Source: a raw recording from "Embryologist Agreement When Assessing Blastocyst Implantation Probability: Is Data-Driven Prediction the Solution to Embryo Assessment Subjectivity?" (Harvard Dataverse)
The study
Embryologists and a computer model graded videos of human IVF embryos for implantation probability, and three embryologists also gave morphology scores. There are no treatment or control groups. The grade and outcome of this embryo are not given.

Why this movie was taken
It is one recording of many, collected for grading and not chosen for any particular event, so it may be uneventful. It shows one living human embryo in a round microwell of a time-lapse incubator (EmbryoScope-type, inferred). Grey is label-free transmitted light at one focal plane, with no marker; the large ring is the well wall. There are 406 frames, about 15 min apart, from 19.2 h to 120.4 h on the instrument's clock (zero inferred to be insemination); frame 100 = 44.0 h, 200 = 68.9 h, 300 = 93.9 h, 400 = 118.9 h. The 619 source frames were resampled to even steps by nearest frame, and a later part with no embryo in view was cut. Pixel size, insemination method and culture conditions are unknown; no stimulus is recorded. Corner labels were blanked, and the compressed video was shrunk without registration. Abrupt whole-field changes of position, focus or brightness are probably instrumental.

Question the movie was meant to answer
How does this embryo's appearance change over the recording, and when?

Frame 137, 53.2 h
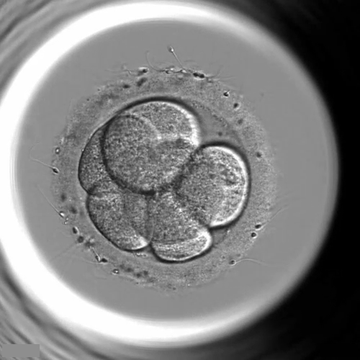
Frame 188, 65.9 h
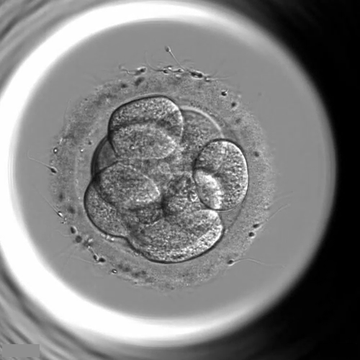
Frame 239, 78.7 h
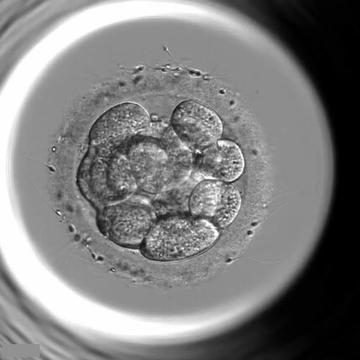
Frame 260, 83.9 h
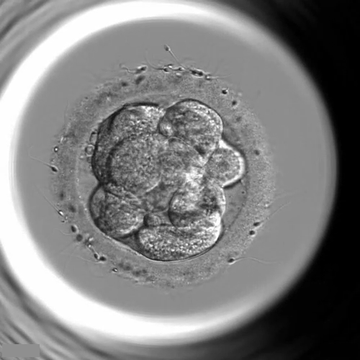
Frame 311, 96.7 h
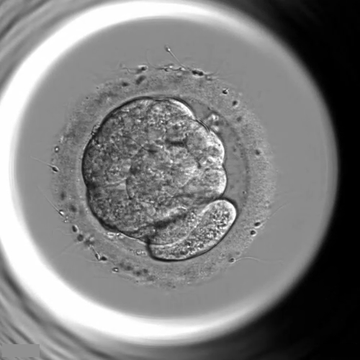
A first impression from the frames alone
The excluded cell may trace back to the four-cell blastomere that deformed, with no visible third-round division. Seen: the daughter that formed at about 41.2 h and bulged toward the zona at 42.2 h seems to hold the same place at 45–53 h. A broad cell of similar profile stays there at 53.7, 56.7 and 65.4 h, and becomes the excluded cell. The notes time its lack of division only from 65.9 h and place the missing third-round division in overlap. The sheets show no clear split of this cell, and its profile already looks smaller than the largest four-cell neighbour at 45–51 h. Inference: it may have come from an unequal division and then skipped the third round, which would link early cortical deformation, cycle arrest and later exclusion in one lineage. The alternative is one division out of plane, leaving an eight-cell-stage daughter; its later size fits that as well.

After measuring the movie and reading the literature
The left-out cell probably did divide after all
In this one human embryo the cell left outside the compacted ball can plausibly be followed back to an early cell that briefly bulged, but that early cell probably divided along with its neighbours, partly hidden in the image, instead of skipping a division.

No other focal planes, cell marker or nuclear count exist, so whether the knob-bearing cell made its third division cannot be settled outright. What follows concerns 1 cell in 1 movie.

Lineage. The right two-cell blastomere divides at frames 87-88. Its bottom daughter elongates and at frame 93 (42.2 h) shows a narrow knob, gone by frames 98-102. The change is large while the surroundings are still (31.8 against 0.8). A cell holds that position in every frame from 97 to 317 and ends outside the morula. The trace is by position, weakest at frames 139-147, 220-232 and 288-293.

Division. The left cell divides at frame 134 and the top cell at 138-139, when a further outline appears upper right. At frames 143-147 the bottom figure becomes tall and resolves into a lower cell and a granular cell overlapping it. Eight outlines, as expected if all four cells divided once, can be laid on frame 147; 7 of 8 match edges better than 95% of random ellipses, but support is weaker at frames 168 and 184. The excluded cell is later 0.04-0.07 of zygote volume, not a quarter. Against this: no furrow was followed, the right cell shrinks at frame 143 and may be the granular cell's parent, and the bottom cell already fitted small at frames 102-133. That smallness is at least partly overlap: it was 86x82 px beside a neighbour of 92x85 at frame 90, and an edge behind the left cell suggests 88 px at frame 137. I put at least one division at 52-56 h at about 0.75. A further one near 74-77 h is unresolved.

Exclusion. The cell shows no furrow in any frame from 233 to 317 and separates again at the 109.7 h collapse.

Artefact. Stage or focus jumps do not explain frames 93, 139 or 143. Projection into one plane may well have hidden a tilted division, and could also mislead my outline count.

Other movies. Knob then exclusion: 0 of 3, two only coarsely viewed. A large excluded cell: 1 of 3, OPHM_1488, where it shows no split in sampled frames while neighbours divide.

Literature. The nearest opened paper, PMC5575028, follows excluded cells from abnormal cleavages with genotyping. Exclusion is routinely graded (PMC9883889) and occurred in 204 of 835 embryos in PMC10772106. The source article was not available. Only the knob-to-exclusion sequence is left as new, unreplicated.

Verdict: a real bulge and a real excluded cell, plausibly one lineage; a skipped division or unequal birth is not supported. Cause untested.

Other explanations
(1) S skipped the third round (reader), about 0.15. For: no furrow seen; small fit at f102-133; a bottom cell always present. Against: eight outlines would then need E or N to give three cells by f147; S looked nearly as large as N at f90. The remaining 0.10 is cannot tell.
(2) S divided at f138-139, sister C or UR (inside the 0.75). S changes shape abruptly at f139.
(3) Unequal division made S small: not established; 86x82 against N 92x85, E partly hidden.
(4) The knob causes or predicts exclusion: untestable in one cell; 0 of 3 other movies.
(5) Instrument or processing. Annulus 0.6-0.8 at f93, f139, f143 excludes a stage or focus jump; f317 does carry one (6.6), and f160 is blurred. Single-plane projection is the real hazard: it can hide a tilted division and make S look small, which may have produced the reader's impression, and it can also produce false overlap outlines for mine. Nearest-frame resampling (619 to 406) can hide a short furrow and gives the zigzag in the difference trace.

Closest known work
PMC5575028 (opened, passages; nearest): in some embryos with excluded cells, abnormal later cleavages were seen by time lapse and the cells followed until they failed to join the compacting morula; 9 of 11 excluded cells had detectable DNA and showed chromosome loss. Same: tracing an excluded cell back to an earlier cleavage. Differs: genotyped and abnormal mitoses; here neither.
PMC9883889 (opened, passages): defines exclusion and extrusion in human time-lapse embryos and reports more irregular and chaotic division with exclusion. Same: blastomere left outside. Differs: no knob and no single-cell trace in the passages read.
PMC10772106 (opened, passages): 204 of 835 blastocysts (24%) came from morulae with excluded cells; all embryos with anomalous early cleavage were partially compacted (138 of 319 partial morulae by its table, so 181 followed normal cleavage).
PMC13124717 (opened, passages): the same association in 3,103 transferred blastocysts.
PMC7571684, PMC5081708: abstracts only, not opened; blastomere fate and genealogy by time lapse.
Left as new: only the knob-to-exclusion sequence in one cell, unreplicated and untested.

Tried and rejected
Single-plane volumes as proof of division: biased low, kept only as bounds. Frame difference as a division detector: the f93 bulge is its largest bottom peak. Outline scoring as proof of eight cells: 7 of 8 at f147, weaker at f168 and f184; the ellipses were placed by eye before scoring. R/G overlap at f139-142 as a ninth cell: unresolved. Division of S'' at f220-232 (profile 94x58 at f219 to 78x44 at f236): possible, confounded by a neighbour moving over it. Nuclei not used.

